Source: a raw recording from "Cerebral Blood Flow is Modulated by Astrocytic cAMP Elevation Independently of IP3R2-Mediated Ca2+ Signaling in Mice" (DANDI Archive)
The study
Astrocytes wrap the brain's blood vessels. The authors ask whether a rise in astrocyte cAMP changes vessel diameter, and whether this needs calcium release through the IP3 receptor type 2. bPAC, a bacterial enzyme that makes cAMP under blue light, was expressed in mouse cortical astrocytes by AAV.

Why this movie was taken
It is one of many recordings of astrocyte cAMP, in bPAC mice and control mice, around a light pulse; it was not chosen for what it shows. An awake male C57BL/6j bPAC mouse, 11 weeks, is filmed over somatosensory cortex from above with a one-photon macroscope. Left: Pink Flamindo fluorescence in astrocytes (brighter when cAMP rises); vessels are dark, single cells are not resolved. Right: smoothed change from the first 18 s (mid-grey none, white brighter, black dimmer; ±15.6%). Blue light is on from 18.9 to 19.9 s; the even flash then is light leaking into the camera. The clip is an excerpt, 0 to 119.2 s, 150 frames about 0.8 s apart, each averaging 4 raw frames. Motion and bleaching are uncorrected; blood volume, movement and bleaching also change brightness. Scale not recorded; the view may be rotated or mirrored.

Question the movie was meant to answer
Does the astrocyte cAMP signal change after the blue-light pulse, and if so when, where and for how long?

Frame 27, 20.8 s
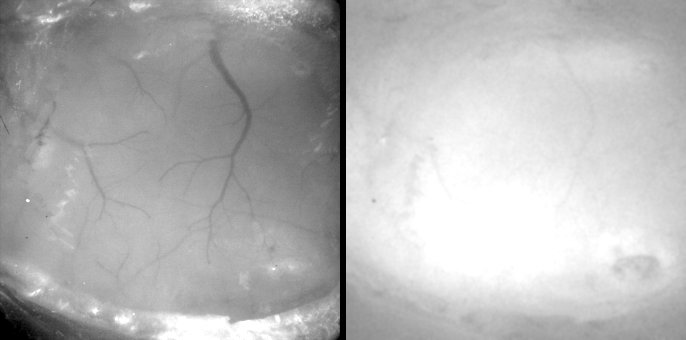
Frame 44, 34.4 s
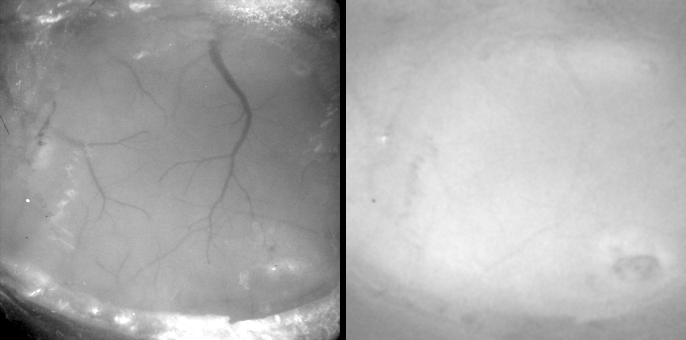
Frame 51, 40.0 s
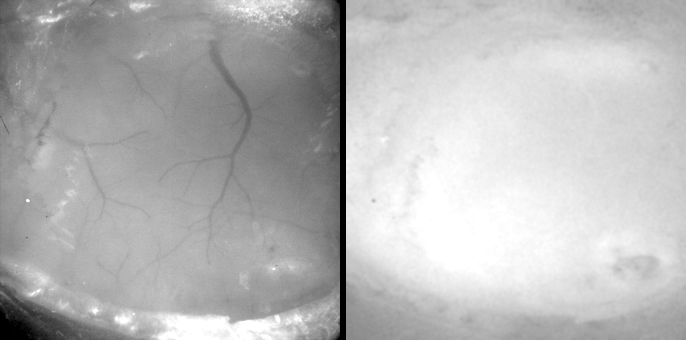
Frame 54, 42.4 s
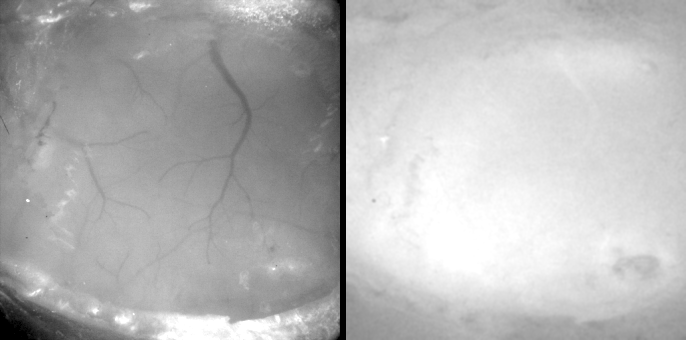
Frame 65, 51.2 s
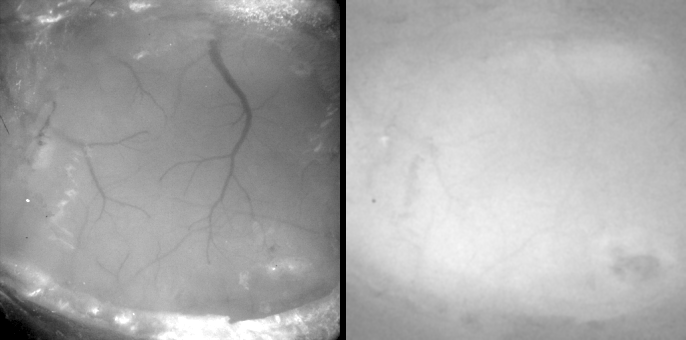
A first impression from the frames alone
The regions trade rank: the strongest early astrocyte signal is not the longest lasting. Seen: the map is brightest in the lower-left cortex from 20.8 to about 45 s. The two sides are level near 79 s, and by 88 to 109 s the remaining signal is centred nearer the main vessel, with the left dimmer. Inference: different amplitudes with one shared decay shape cannot cross, so the regions must differ in decay time course. Possible causes are different phosphodiesterase capacity, more cAMP hidden behind a weak or saturated sensor signal, a different bPAC to sensor ratio, or uneven bleaching by the excitation or the pulse. If clearance differs, PKA would be engaged for different times in neighbouring cortical territories after the same pulse.

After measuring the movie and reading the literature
Brightest cAMP patch is not the longest lasting
After one blue flash, the cortical area with the strongest early astrocyte cAMP signal faded below a neighbouring area in two of three mice, possibly because the flash was stronger where the signal lasted longer, though the cause was not tested.

What was not tested comes first: there was no graded light pulse, no phosphodiesterase inhibitor, no no-pulse recording and no histology, so the cause of this effect is inferred.

What is seen. After the pulse the lower-left cortex is brighter than the lower cortex beside the main vessel by 1.0-1.3 %. They are level near 79 s, and later the order is reversed by 1.0 %. Right minus left goes from -3.0 to +1.7 %. Baseline scatter is about 0.1 %, motion at most 0.05 pixel, and the unclipped panel shows the same crossing. In the main movie it survives subtraction of the control's drift or of the regions' own pre-pulse slope. Frame averaging cannot create it; summing over depth might shape it.

How often. The reversal appears in 4 of 5 bPAC movies, from 2 of 3 mice, and in 3 of 5 movies after own-slope correction. One mouse does not show it. The single control shows no response beyond 0.3 % after the flash and drifts the other way.

What could cause it. The regions do not behave as scaled copies of one curve. The light leaking into the camera during the pulse is a rough map of blue dose, and it follows half-decay time in the 5 bPAC movies (0.90 to 0.54), while in main it hardly follows early amplitude (0.39). A dose model using the leak improves on a shared kinetic shape in 5 of 5. This suggests that strongly lit areas exceed the sensor's ceiling and take longer to return into range. But letting clearance time vary with the leak fits as well or better in 4 of 5, horizontal position does about as well as the leak in several, and the alternative leak definition is weaker in 5 of 5. Two region pairs go the wrong way for dose. A free linear drift per pixel fits best, at the cost of more parameters; against it, the drift needed does not match pre-pulse drift consistently. Regional blood volume cannot be removed with one colour. I put uneven dose at about 45 %, drift 20 %, clearance or expression 15 %, blood volume 15 %.

What is known. The source paper could not be found to read. Saturation of height with prolonged recovery after strong bPAC stimulation is established in cultured cells (PMC13360413; also PMC5544736, a check, and PMC8522238). A rank reversal between areas of astrocyte cortex was not found in print, but it would follow from that principle. Different clearance between territories remains possible and unproven, about 12 %. The safe message is modest: in these movies, early brightness does not tell how long the local signal lasts.

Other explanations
1. Regional bleaching or slow drift, about 20 %. For: a common measured shape plus one linear drift per pixel fits best of all (rms 0.24, 0.20, 0.30, 0.35, 0.20), though it has one more free number per pixel. Own-slope correction removes the reversal in rec_16130239. Against: in main it needs +0.8 %/min (LM-LL) where the pre-pulse slope is +0.1; in rec_16130242 +0.7 where it is -0.8. Needed and pre-pulse drift correlate with mixed sign (+0.51, -0.90, +0.21, -0.47, +0.64). LM-L rises then falls (2.1, 2.8, 2.0), unlike a line. The control drifts the other way (1 movie, another mouse).
2. Regional clearance (phosphodiesterase) or bPAC expression difference, about 15 %. Clearance following the leak or position fits as well as dose. Against: decay geometry is similar in two mice with different vessels (late-map correlation 0.86-0.88), which suggests the rig or a repeated injection site.
3. Regional blood volume, about 15 %. Vessels show in late maps; one colour, so not testable here.
4. Mixed or other causes, about 5 %. Motion and display clipping are excluded by checks.

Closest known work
Nearest: PMC13360413 (passages opened): bPAC-F198Y with an Epac FRET sensor in HEK293T cells; response plateaus above 50 % light, and saturating pulses give a plateau and a recovery of about 400 s. Same principle as the leading reading; cultured cells, no regional rank reversal. What is left as new is only the reversal in astrocyte cortex in vivo, with cause untested.
PMC5544736 (passages opened): Pink Flamindo with bPAC in HeLa cells; peak and duration depend on blue stimulus length, and the sensor saturates in cells. Same sensor and enzyme; no tissue map.
PMC8522238 (passages opened): longer pulses give larger, longer cAMP currents in neurons with PACmn.
PMC6981284 (passages opened): Pink Flamindo in cortical astrocytes in vivo; cell-to-cell amplitude heterogeneity after noradrenergic stimulation; no bPAC.
PMC12554215 (opened): DdPAC in cortical astrocytes; searched terms gave nothing on decay.
PMC4298566 (opened, terms not matched): bPAC in sperm; abstract only.

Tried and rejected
One common clearance rate as a demonstrated result: withdrawn, because a check shows varying clearance fits as well. Lag-only model: worse than scale plus drift in main (LM-LL rms 0.68 v 0.27). First kinetic fit stayed at its starting values and is discarded; refitted in checks. The kinetic models also miss fluctuations common to all pixels: a shared measured shape alone gives rms 0.59, 0.78, 0.51, 0.71, 0.40, better than the dose model in rec_16130242 (0.865) and equal in rec_16130239, so gains over the parametric shared shape should not be over-read. Early amplitude used as the dose: almost no gain in main and rec_16130242, small in rec_16130224, and gains with reversed sign in rec_16130239 and rec_16130237. Baseline brightness does not explain decay in main (rho 0.10; dose fit 0.667). First vessel registration crashed, redone in a check. Part of a check's output was cut off; missing region values come from a check. The control's leak map is poorly comparable because its bright area was masked.

